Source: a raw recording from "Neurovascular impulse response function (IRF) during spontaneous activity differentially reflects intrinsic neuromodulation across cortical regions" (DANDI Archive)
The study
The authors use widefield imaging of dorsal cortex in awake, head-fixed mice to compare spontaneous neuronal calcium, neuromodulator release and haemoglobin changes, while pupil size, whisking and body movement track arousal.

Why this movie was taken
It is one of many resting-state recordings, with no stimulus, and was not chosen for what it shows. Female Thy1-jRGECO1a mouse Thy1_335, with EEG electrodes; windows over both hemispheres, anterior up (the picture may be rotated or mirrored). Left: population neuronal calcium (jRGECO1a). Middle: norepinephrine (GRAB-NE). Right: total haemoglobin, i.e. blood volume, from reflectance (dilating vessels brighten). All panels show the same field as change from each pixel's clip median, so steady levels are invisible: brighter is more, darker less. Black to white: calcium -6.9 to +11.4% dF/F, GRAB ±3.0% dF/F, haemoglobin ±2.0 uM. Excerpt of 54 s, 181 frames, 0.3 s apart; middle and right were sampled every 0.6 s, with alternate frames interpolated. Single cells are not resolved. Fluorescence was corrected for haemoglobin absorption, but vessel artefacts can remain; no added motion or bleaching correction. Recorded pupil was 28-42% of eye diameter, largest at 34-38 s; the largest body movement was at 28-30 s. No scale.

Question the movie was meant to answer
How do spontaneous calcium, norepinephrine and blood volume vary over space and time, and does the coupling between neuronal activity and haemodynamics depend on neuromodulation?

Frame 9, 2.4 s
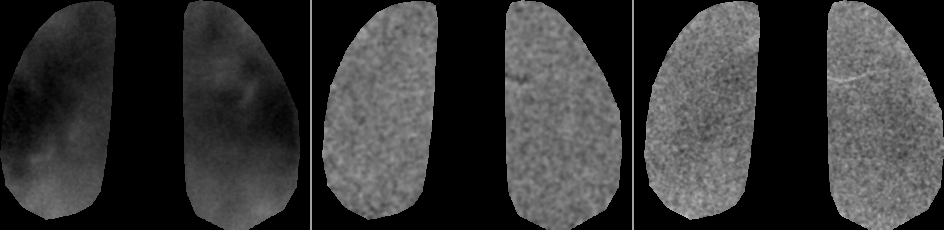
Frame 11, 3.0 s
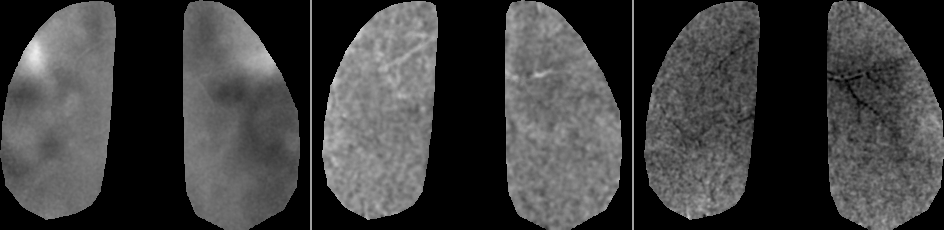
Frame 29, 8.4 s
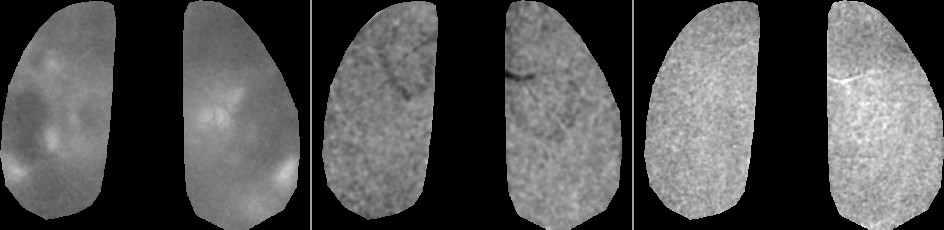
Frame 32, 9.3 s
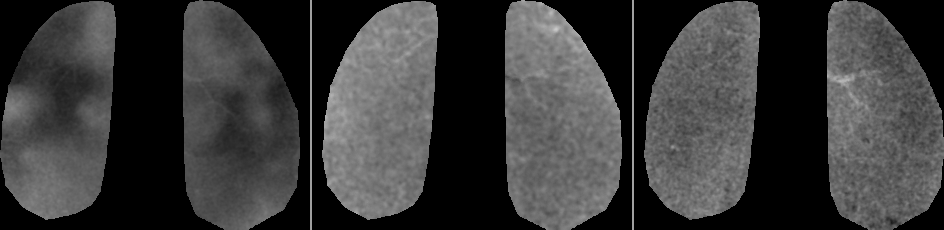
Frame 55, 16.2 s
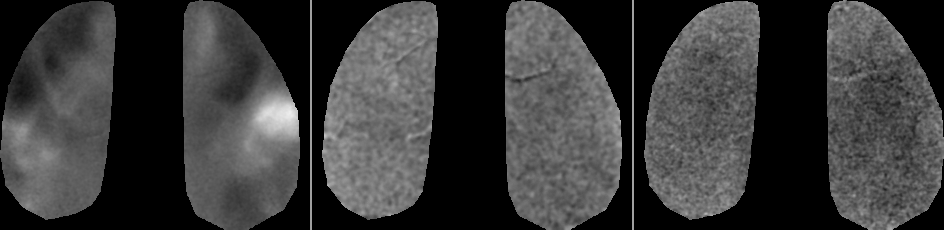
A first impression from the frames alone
A compact anterolateral cortical node keeps its place and switches on and off separately from its surroundings. Frames: the pyramidal population at nearly the same small site stands out as active at 1.5, 8.4, 10.8, 12.3, 18.3, 18.6, 26.1, 36.9 and 47.7 s. At 16.2 s it is a discrete spot more silent than its surroundings, and at 18.3 s a quieter gap separates it from the active lateral margin. At 18.3 to 18.6 s a similar patch is active opposite. The earlier notes merged it into one anterolateral territory. Inference: it may be a functional unit with its own thalamic or callosal drive, for example an orofacial, whisker or forelimb sensorimotor representation. Two-way switching argues against a simple bright spot, but locally strong expression or a clearer patch of window would amplify both directions.

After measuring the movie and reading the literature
A small fixed cortical patch with mirror partner
In one resting mouse, in both recordings opened, a roughly half-millimetre patch near the front outer edge of the imaged cortex often becomes brighter or darker than the tissue around it, in the same place and partly in step with a mirror patch, but it mostly follows its neighbours and looks like one ordinary unit of the cortical map.

The first reader saw a compact calcium patch in the left anterolateral cortex that keeps its place and turns brighter or darker than its surroundings. The patch is there. A map of local contrast over the clip shows it as one of the strongest spots, with another at the mirror position. All nine frames listed as bright are locally bright, and the one listed as dark is locally dark. Bright and dark extrema fall on it 33 and 29 times in 181 frames, against a median of none elsewhere.

The claim of separate switching must be narrowed. The patch follows its ring at r=0.92 with about 1.3 times the swing, and opposes it in sign in only 10 of 181 frames. Locally strong expression or a clear window would explain the larger swing, and no baseline image exists to exclude that. Yet 14% of its variance is left after the ring and hemisphere mean, well above pixel noise, and about 10% under a cross-validated model of eight surrounding sectors. In this movie, vessel-scale signals elsewhere account for about 18% of that residual, so some may be motion or blood; in the second recording they are at chance.

The mirror patch is partly synchronised. Residuals correlate at 0.48 across sides, and 13 of 21 strong left departures have a partner, against about 8 by chance. Under the strict model the correlation falls to its control limit here and is 0.38 in the second recording. Neither value is exceptional among cortical sites. Three of the nine listed bright frames are one-sided.

It repeats in the only other recording opened of this mouse: positions predicted by aligning the maps lie within 1-3 pixels of hotspots, and the strict residuals there again rank among the top sites. In two other mice a bright hotspot lies in a similar place, but I matched these by eye, and in one of them the dark phase is weak.

My reading is one ordinary domain of the sensorimotor map, about half a millimetre wide if the pixel size from a related paper applies. Local blood volume rises after local calcium, which fits real neuronal activity. Body part, thalamic drive and callosal drive are untested. Widefield calcium has already been divided into about 115 repeatable domains per hemisphere with bilateral clustering, and spontaneous activity is known to reveal homotopic regions. What remains new is this single site in one mouse. The source paper was not found; its record does not mention it.

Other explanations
1. Local gain (expression or clear window). For: gain 1.26-1.43 in all mice; baseline image unavailable. Against: residual after fitting gain is well above the noise bound and correlates across sides. Probably contributes; about 15% as main cause.
2. Vessel or haemoglobin artefact. For: mirror-site blood-volume contrast is at the 98th percentile in both recordings, and vessel-scale components share 17-18% of the residual here. Against: not vessel-shaped; left-site blood-volume contrast is 84th and 49th percentile; blood volume follows calcium. About 4%.
3. Motion. The vessel-scale components are also a proxy for motion and brightness changes; no true motion trace was possible. Against: about 80% of the residual is not explained by them, and the second recording is at chance. About 3%.
4. Blend of neighbouring territories. For: 86-90% of variance shared. Against: cross-validated eight-sector residual near the top of all sites in both recordings. About 3% as the whole account.
5. Crosstalk with the green sensor. Local GRAB contrast correlates 0.31 (left, main) and 0.42 (left, second) with local calcium, but 0.24 and -0.10 on the right. Not resolved; GRAB contrast itself is unremarkable at three of four sites, 92nd percentile at the fourth.
6. Movement-related activation: local contrast against body movement r=0.56 here, 0.30 in the second recording; whisking 0.25 and 0.67. 27 bins, many comparisons, inconsistent; compatible with the best explanation.

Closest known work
Nearest: PMC10174627 (passages opened). Independent component analysis divides mouse cortex into about 115 domains per hemisphere from spontaneous widefield calcium, smaller and rounder in primary sensory areas, repeatable within an animal, with bilaterally symmetric clusters. Same: small fixed domains with separable time courses. Differs: GCaMP6s, longer recordings, no statement on this site or its dips in what I read. Left as new: only the description of this one site, with bright and dark departures, in one Thy1-jRGECO1a mouse.
PMC5328594 (passages opened): spontaneous motifs, homotopic signals, mouth, nose and forelimb regions named. Same principle; no such isolated node in the passages read.
PMC8514445 (passages opened): spontaneous motifs used to predict area boundaries.
PMC11177117 (passages opened): related microscope, used for pixel size.
PMC7179949 (abstract only): LocaNMF local components.

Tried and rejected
The first haemoglobin and GRAB comparison used panels misaligned by 10 px; only its noise bound is used, the rest was redone in a check. First script failed on a missing module. Strong bilateral coupling is not claimed, because the strict surround model weakened it. Two-way switching is not claimed for other mice: dark extrema were 2-3 at a fixed threshold, and with a scaled threshold 4 and 11 in mouse 307 (75th and 94th percentile) but 20 in mouse 302 (99th). Behaviour correlations were inconsistent.
Could processing have made it? The contrast filter can sharpen a smooth gradient and adds a dark surround, but unfiltered patch-minus-ring values and the cross-validated model show the patch too. Clip-median subtraction hides steady levels and sets what counts as bright or dark; a patch below its median need not be silent. Calcium frames were real samples every 0.3 s, not interpolated, but only 54 s of a 10-minute recording was seen. Widefield projection mixes depths and scattered light, which inflates the shared signal and limits size estimates.

